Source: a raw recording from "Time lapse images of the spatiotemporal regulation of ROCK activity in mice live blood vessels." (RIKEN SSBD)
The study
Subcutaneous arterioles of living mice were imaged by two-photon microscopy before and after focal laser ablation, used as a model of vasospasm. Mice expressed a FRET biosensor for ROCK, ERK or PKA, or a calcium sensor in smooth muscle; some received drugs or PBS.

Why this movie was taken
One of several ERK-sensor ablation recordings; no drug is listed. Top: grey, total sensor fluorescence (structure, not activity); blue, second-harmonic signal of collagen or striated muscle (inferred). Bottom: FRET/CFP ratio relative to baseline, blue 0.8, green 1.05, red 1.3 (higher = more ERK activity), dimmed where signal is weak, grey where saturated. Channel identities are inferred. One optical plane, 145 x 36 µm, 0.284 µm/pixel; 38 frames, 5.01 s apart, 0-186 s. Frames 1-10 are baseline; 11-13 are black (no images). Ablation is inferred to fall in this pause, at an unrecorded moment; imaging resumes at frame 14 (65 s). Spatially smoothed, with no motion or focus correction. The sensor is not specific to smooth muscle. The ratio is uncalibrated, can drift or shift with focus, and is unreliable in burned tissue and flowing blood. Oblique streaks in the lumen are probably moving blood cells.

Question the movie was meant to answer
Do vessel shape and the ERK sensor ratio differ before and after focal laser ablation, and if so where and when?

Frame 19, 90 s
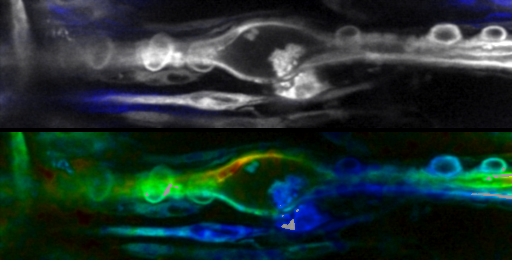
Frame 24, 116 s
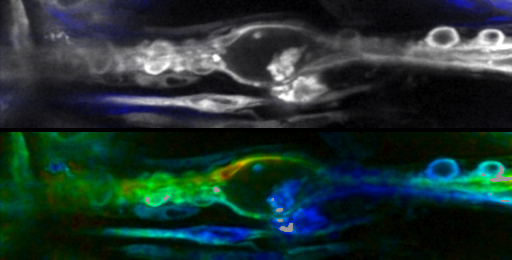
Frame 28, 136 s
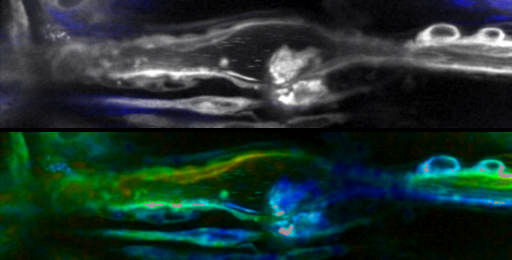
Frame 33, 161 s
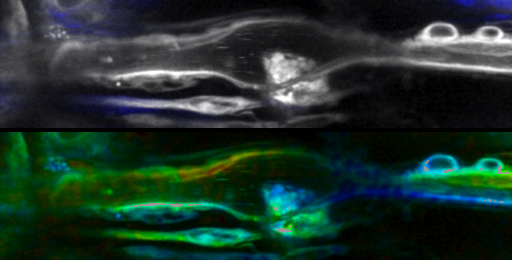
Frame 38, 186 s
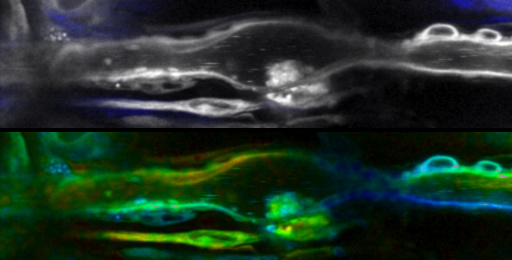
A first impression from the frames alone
Two neighbouring perivascular cells swap ERK-sensor rank after flow returns. Seen: until 116 s the spindle cell reads lower than the flat cell a few micrometres away. By 186 s it reads clearly higher (about 1.09), while the flat cell and lower wall remain in the low-to-near-baseline range. Global ratio drift should not reverse the order of two cells in the same plane, and the spindle cell's shape and brightness hold. Inference: a cell-specific ERK response, perhaps in a fibroblast, begins about when flow resumes at 121 s. The two cells may instead differ in bleaching or depth.

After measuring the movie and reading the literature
Spindle cell and burn debris both regain signal
After a laser burn beside a small artery, one nearby spindle-shaped cell's sensor reading starts low and climbs past its neighbour's, but the burned lump and two nearby cell processes climb too, so the change is real but is not specific to that cell and cannot be read as ERK activity.

What decides between kinase and non-kinase causes is missing: no dead sensor, pH reporter, MEK inhibitor or separate channel traces. The cause is therefore untested, and everything here rests on one cell in one movie.

The first reader saw the rank swap correctly. When imaging resumes, the body of the spindle cell reads 0.84 and the flat cell on the wall 0.92. The spindle climbs, crosses near 150 s and ends at 1.09, against 0.95. Its shape and brightness hold, and its dim and bright parts rise equally. Its tail started level with the flat cell, so only the body reverses.

The claim of a cell-specific response fails. Of 12 reliably tracked structures, five rise by more than 0.1: the spindle, the lower burned mass, the luminal aggregate and two processes beside the burn. Several of these also overtake the flat cell. All four structures centred within 16 µm of the burn rise, and early on the ratio falls along the spindle toward the burn. Before ablation the flat cell read 0.98 and strands in the spindle's strip 1.01-1.10. If the spindle is one of these, which is inferred, the late order is the original order, and the event is a dip and recovery.

I favour a non-kinase disturbance of the sensor near the burn that fades, at about even odds. YFP-based sensors are confounded by pH, although in one oxygen-deprivation study pH explained less than a fifth of the signal. Several measurements go against this account. The downstream wall was just as low and did not recover. The flat cell hardly moved. Of four structures 16-22 µm from the burn, only the spindle rose. The spindle and burned mass share a trend but no finer fluctuations, so they may rise for different reasons. The burned lump may also hold a living, injured cell.

The link to returning flow is loose. Flow reappears at 116-121 s; fitted onsets for the body range from about 90 to 133 s according to the model.

The movie is a single plane with every frame kept, and smoothing cannot explain a rise in the tail 41 µm from the burn. A small focal shift cannot be excluded. None of three other ERK movies shows such a swap, but none offers a matching cell.

The source paper was not found. The nearest work opened saw no ERK change after brief aortic clamping in bladder. A burn-side cell and burned material regaining ratio within a minute was not found in print. Its value is mainly as a caution: near a burn, a rising ratio should not be read as ERK activation without a dead-sensor control.

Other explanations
1. Real ERK recovery or activation in an injured perivascular cell: about 25%. For: shape and brightness hold, neighbour does not follow, downstream low wall does not recover. Against: burned mass and two processes also rise; start is abnormally low, end near probable baseline; in vivo sensor responses cited took about 10 min (PMC5112504, sampled coarsely).
2. Reflow clearing ischaemic acidosis: a form of the lead account, about 15% of the total and included in its 50%. For: onset near reflow. Against: flat cell, nearer the lumen, does not follow; onset depends on the fit; one event.
3. Focus or depth change: about 10%. Against: outline, brightness and all intensity strata stable. The y movement leaves some z shift possible.
4. Added light or second-harmonic bleed: about 5%. Against: equal rise in dim and bright strata; the body, with flat second harmonic, rises as much as the tail, where it falls 57 to 21.
5. Decoding, clipping or smoothing: about 3%. Against: the never-clipped tail, 41 µm from the burn, rises by 0.20.
Remainder, about 7%: none of these.

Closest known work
Nearest: PMC5112504 (opened), in vivo EKAREV in mouse bladder. Same: ERK sensor, interrupted and restored flow. Differs: urothelium, no burn; 1-min aortic clamping gave no significant ERK change at 9 min; stretch raised ERK within about 10 min. Left as new: a burn-side perivascular cell and burn material regaining ratio within a minute.
PMC4337632 (opened): ERK waves from epidermal wounds; 5-min frames, no vessel.
PMC6387119 (opened): review of ERK sensor mice; laser-wounded urothelium and intestinal ischaemia; no minute-scale perivascular recovery in the passages read.
PMC8471286 (opened): pH lowers YFP-based FRET signal in oxygen-glucose deprivation (pH 6.7), but under 20% of the ATeam change; cultured cells, other sensor. This limits the pH account as well as supporting it.
PMC2672938 (opened): ECFP and EYFP intensities fall at low pH.
PMC5769656 (opened): membrane wounding raises cAMP and calcium in neighbouring cultured cells; no ERK.
PMC7383902 (opened): review; ERK and PKA in thrombosis; no match in the passages read.

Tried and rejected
- Whole-field drift: 7 of 12 structures move by under 0.05.
- Lockstep with the burned mass: my first reading; withdrawn, because only the trend is shared.
- Burn-centred recovery as a complete account: weakened by the downstream wall and flat cell.
- Recovery front along the spindle: breakpoints scatter 93-141 s with no credible direction.
- Exact onset at 121 s: depends on the fit.
- Second harmonic, intensity dependence, repeated frames: do not explain the rise.
- Projection, averaging, excerpting: one plane, every frame kept, no projection. Smoothing cannot carry burn light 41 µm to the tail. The files give only a rendered, clipped ratio, so separate channels cannot be checked.
- 200625_06: tissue under the vessel turns greener near a saturated leak; ambiguous, not counted.

